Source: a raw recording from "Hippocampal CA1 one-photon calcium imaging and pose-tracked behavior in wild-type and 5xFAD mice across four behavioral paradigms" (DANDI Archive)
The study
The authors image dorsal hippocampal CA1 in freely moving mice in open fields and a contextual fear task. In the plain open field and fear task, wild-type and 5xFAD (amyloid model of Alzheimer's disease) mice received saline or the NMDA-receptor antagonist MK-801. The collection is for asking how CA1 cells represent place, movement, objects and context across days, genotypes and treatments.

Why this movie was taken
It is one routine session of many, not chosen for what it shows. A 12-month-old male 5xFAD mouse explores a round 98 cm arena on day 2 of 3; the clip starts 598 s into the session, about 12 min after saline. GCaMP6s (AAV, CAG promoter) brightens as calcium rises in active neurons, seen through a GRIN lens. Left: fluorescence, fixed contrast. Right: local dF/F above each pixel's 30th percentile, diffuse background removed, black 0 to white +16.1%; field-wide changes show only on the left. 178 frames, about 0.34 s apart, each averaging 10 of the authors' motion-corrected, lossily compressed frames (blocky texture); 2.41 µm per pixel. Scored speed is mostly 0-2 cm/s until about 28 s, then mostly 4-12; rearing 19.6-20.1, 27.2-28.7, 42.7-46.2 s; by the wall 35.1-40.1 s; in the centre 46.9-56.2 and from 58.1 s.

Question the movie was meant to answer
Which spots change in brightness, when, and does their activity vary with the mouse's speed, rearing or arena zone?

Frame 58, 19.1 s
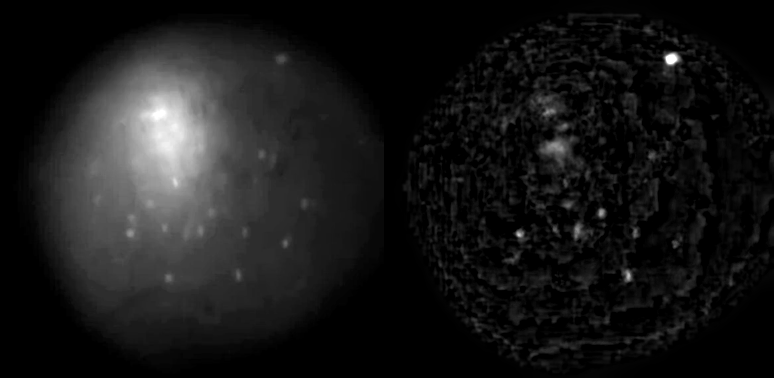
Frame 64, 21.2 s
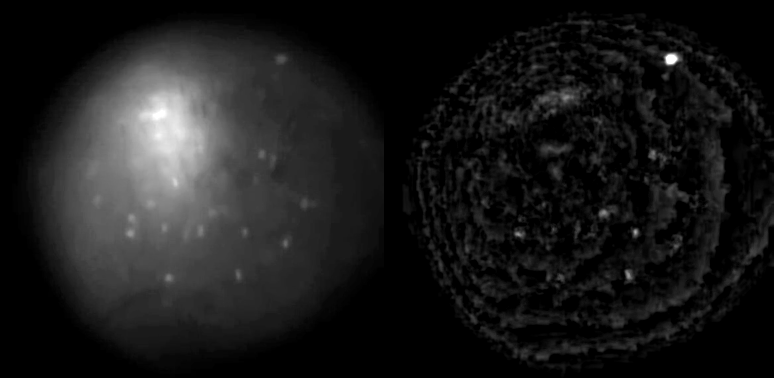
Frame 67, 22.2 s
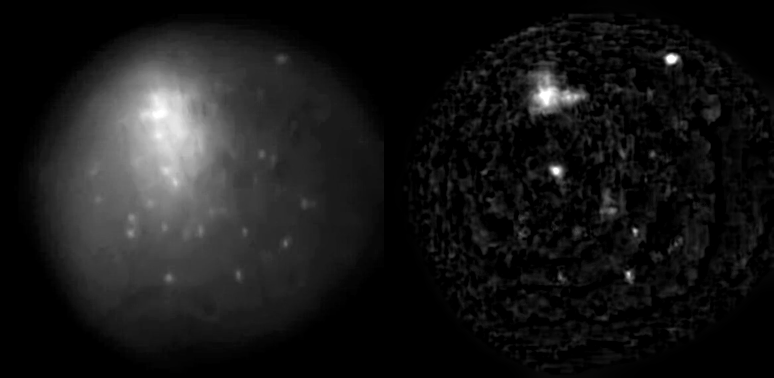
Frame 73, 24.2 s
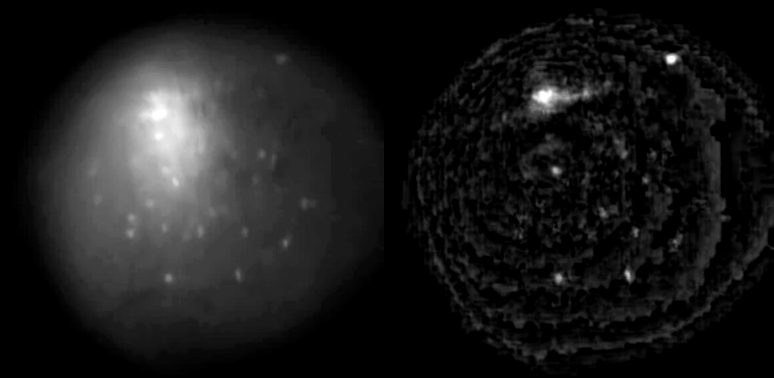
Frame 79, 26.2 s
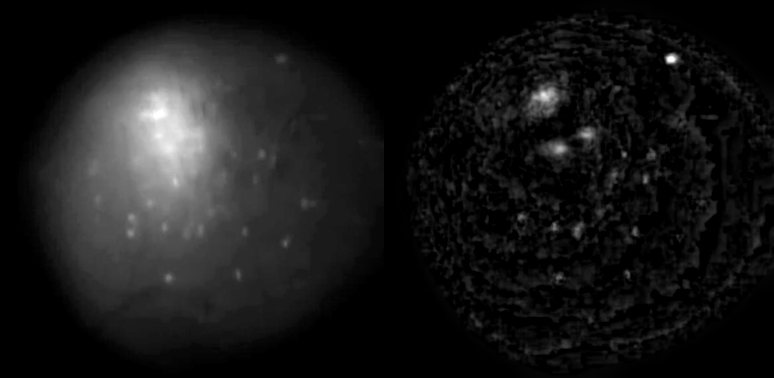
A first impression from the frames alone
The field-wide glow follows movement while resolved cells show no shared response. Seen: the raw glow rises about 20% at 18-20 s, falls about as much at 42-44 s as the mouse slows in the third rear, and recovers with walking. Resolved cells start and stop separately. The notes report r about 0.8 with two-second mean speed, positive in three of four other sessions checked. One part fits speed poorly: the 18-20 s rise comes when scored speed is mostly 0-2 cm/s and just before a rear. Established: microendoscope haze can report summed neurite calcium, as in striatum. Inference: the glow could be CA1 neuropil or afferent activity linked to arousal or movement, blood volume, or optical movement. This signal is normally discarded by background subtraction.

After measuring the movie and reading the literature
Whole-field hippocampal glow rises and falls with movement
In five of six one-minute recordings (four of five mice), the diffuse glow of the hippocampal image was brighter when the animal moved more; the cause was not tested, and blurred calcium signals from many unresolved nerve-cell parts are the likeliest but unproven source.

First, what could not be tested: no calcium-insensitive channel, axial position or blood measure exists in these files, so the cause of the glow is inferred, not shown.

Seen: the CA1 image of this mouse brightens by 22% between 18 and 21.5 s and dims by 22% between 42 and 44.7 s. All five regions measured move together, without measurable lag. The glow follows two-second speed at r 0.77, 0.62 detrended; no circular shift exceeds 0.50. In this clip log speed fits better (0.87), but in the other positive sessions it does not clearly do so. Slow bins at 18-28 s are brighter than slow bins earlier (63.7 against 55.8); small head movements or arousal could explain this, but neither was measured. Rearing has no consistent effect.

The link holds in 5 of 6 sessions, or 4 of 5 mice, including two wild-type mice, so it is not specific to 5xFAD. It fails in F20. It is weak in F30 after detrending (0.29), and speed is coarsely scored in F30 and F48. In one fear session all 11 freezing bouts end darker than they began, one by only 0.1%.

The claim that resolved cells share no response does not hold generally. Spot traces follow the glow, but so does texture without active cells, so those traces are contaminated. Event onsets miss significance in this clip (0.00 with glow change; 0.27 with level, null 0.32). In all five other movies at least one onset measure exceeds its null. The apparent dissociation is therefore 1 of 6.

Cause: lateral shift explains 5%. Bright structures scale only 0.4-0.5 with local background, against 1.0 for pure lamp gain; but dark structures scale 0.7-0.9, and simulated defocus also gives 0.42. Texture sharpness is unrelated to glow here but related in F30 and F48. Extra blood should dim, not brighten (established knowledge). I put pooled out-of-focus calcium at about 60%, focus at 15% and blood at 12%. Averaging and display cannot create seconds-long swings, and a raw-video session shows the same; black-level offset makes percentages approximate.

Nearest opened work: striatal microendoscope haze as pooled neurite activity (PMC6338468); septal photometry has the log-speed shape (PMC9452968); one-photon background is routinely modelled away (PMC7842953). What remains is the movement relation of CA1 haze in six short sessions, not found in print by a limited title-and-abstract search. It is an expected case of a known kind, useful chiefly as a warning.

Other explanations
1. Axial movement, focus or miniscope seating, about 15%. For: would be locked to activity and is untouched by lateral correction; fine/coarse texture ratio tracks glow in F30 and F48 (-0.77, -0.84) and weakly in F20 (0.30); bright-structure slope resembles the defocus control. Against: fine/coarse ratio unrelated in this clip (-0.09), F14 (-0.08) and F07 fear (-0.14) (this ratio had no positive control); a focus shift need not raise a whole-field mean.
2. Blood volume/oxygenation, about 12%. For: broad, seconds-scale, partly multiplicative; a listed photometry contaminant (PMC10939905). Against: more blood should dim the image (established knowledge), opposite in sign. Not measured.
3. LED/cable gain, about 7%. Against: bright structures do not scale fully in this clip; F48 swings -9 to +25% while scored 0-1 cm/s. For: dark structures nearly do.
4. Ambient light by arena position, about 3%. Against: also in the fear chamber and in a nearly stationary mouse by the wall.
5. Lateral shift or bleaching: not supported (R2 0.05; signal reverses repeatedly).
6. Coincidence of slow trends, about 3%: survives detrending and differencing here, but one minute per session is short.

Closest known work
NEAREST OPENED: PMC6338468 (keyword passages). Same: GRIN microendoscope GCaMP6s in freely moving mice, diffuse haze read as pooled axodendritic activity. Differs: striatal cholinergic neurons, slice tests of origin; no speed tuning in passages read. What is left as new: the movement relation of this haze in CA1, 5 of 6 short sessions, cause untested.
PMC9452968 (passages). Same: log-speed shape and large fluctuations when stationary. Differs: septal cholinergic neurons, isosbestic control; activity higher in rearing, which is inconsistent here.
PMC7842953 (passages): large one-photon background fluctuations attributed to out-of-focus neurons and modelled; no behaviour relation seen.
PMC12405281 (passages): 5xFAD CA1 miniscope and alveus LFP; background named only as a limitation.
PMC13661045 (passages): dorsal CA1 photometry in trace fear; no speed tuning seen.
PMC9908073 (passages): contour-free CA1 position decoding after background removal.
PMC8432898 (passages): single-cell velocity tuning, background modelled.
PMC12219470 (passages): dTomato beside GCaMP in CA1, the useful control; no haze-speed analysis seen.
PMC8775446 (passages): CA1 place cells; no haze analysis seen.
PMC9867602 (passages): striatal photometry with movement.
Legaria 2022, PMC10152879: not openable; known by title only.

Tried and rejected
Lateral motion: R2 0.05 with working controls. Adding structure amplitude raises R2 to 0.81, but that amplitude scales with brightness, so it neither proves nor excludes focus; by the stated refutation test (glow fully predicted by displacement) lateral displacement fails and axial displacement is untested. Slope test: cannot cleanly split additive, gain and defocus. Cell-average tracking (0.81): withdrawn, static texture gives 0.90. Local cell signal is 0.2% of glow SD, but high-pass, so it does not bound blurred light from those cells. Removing the cell sum leaves glow-speed r 0.59 in this clip, subject to the same contamination. Log speed is not better than linear in F14 (0.49 vs 0.51), F30 (0.40 vs 0.41) or F48 (0.63 vs 0.63), and barely in F07 fear (0.72 vs 0.70). Rearing: mixed signs in three mice.
Could processing have made it? Display uses one fixed contrast, and the left panel is not background-subtracted; averaging 10 frames blurs fast events but cannot create seconds-long swings. Lossy compression was not tested separately, but F07 fear comes from raw video and shows the same. Black level outside the lens reads 0, possibly clipped, so percentages depend on offset. One-minute excerpts limit all correlations. Frame-level speed, head acceleration and MK-801 sessions were unavailable.

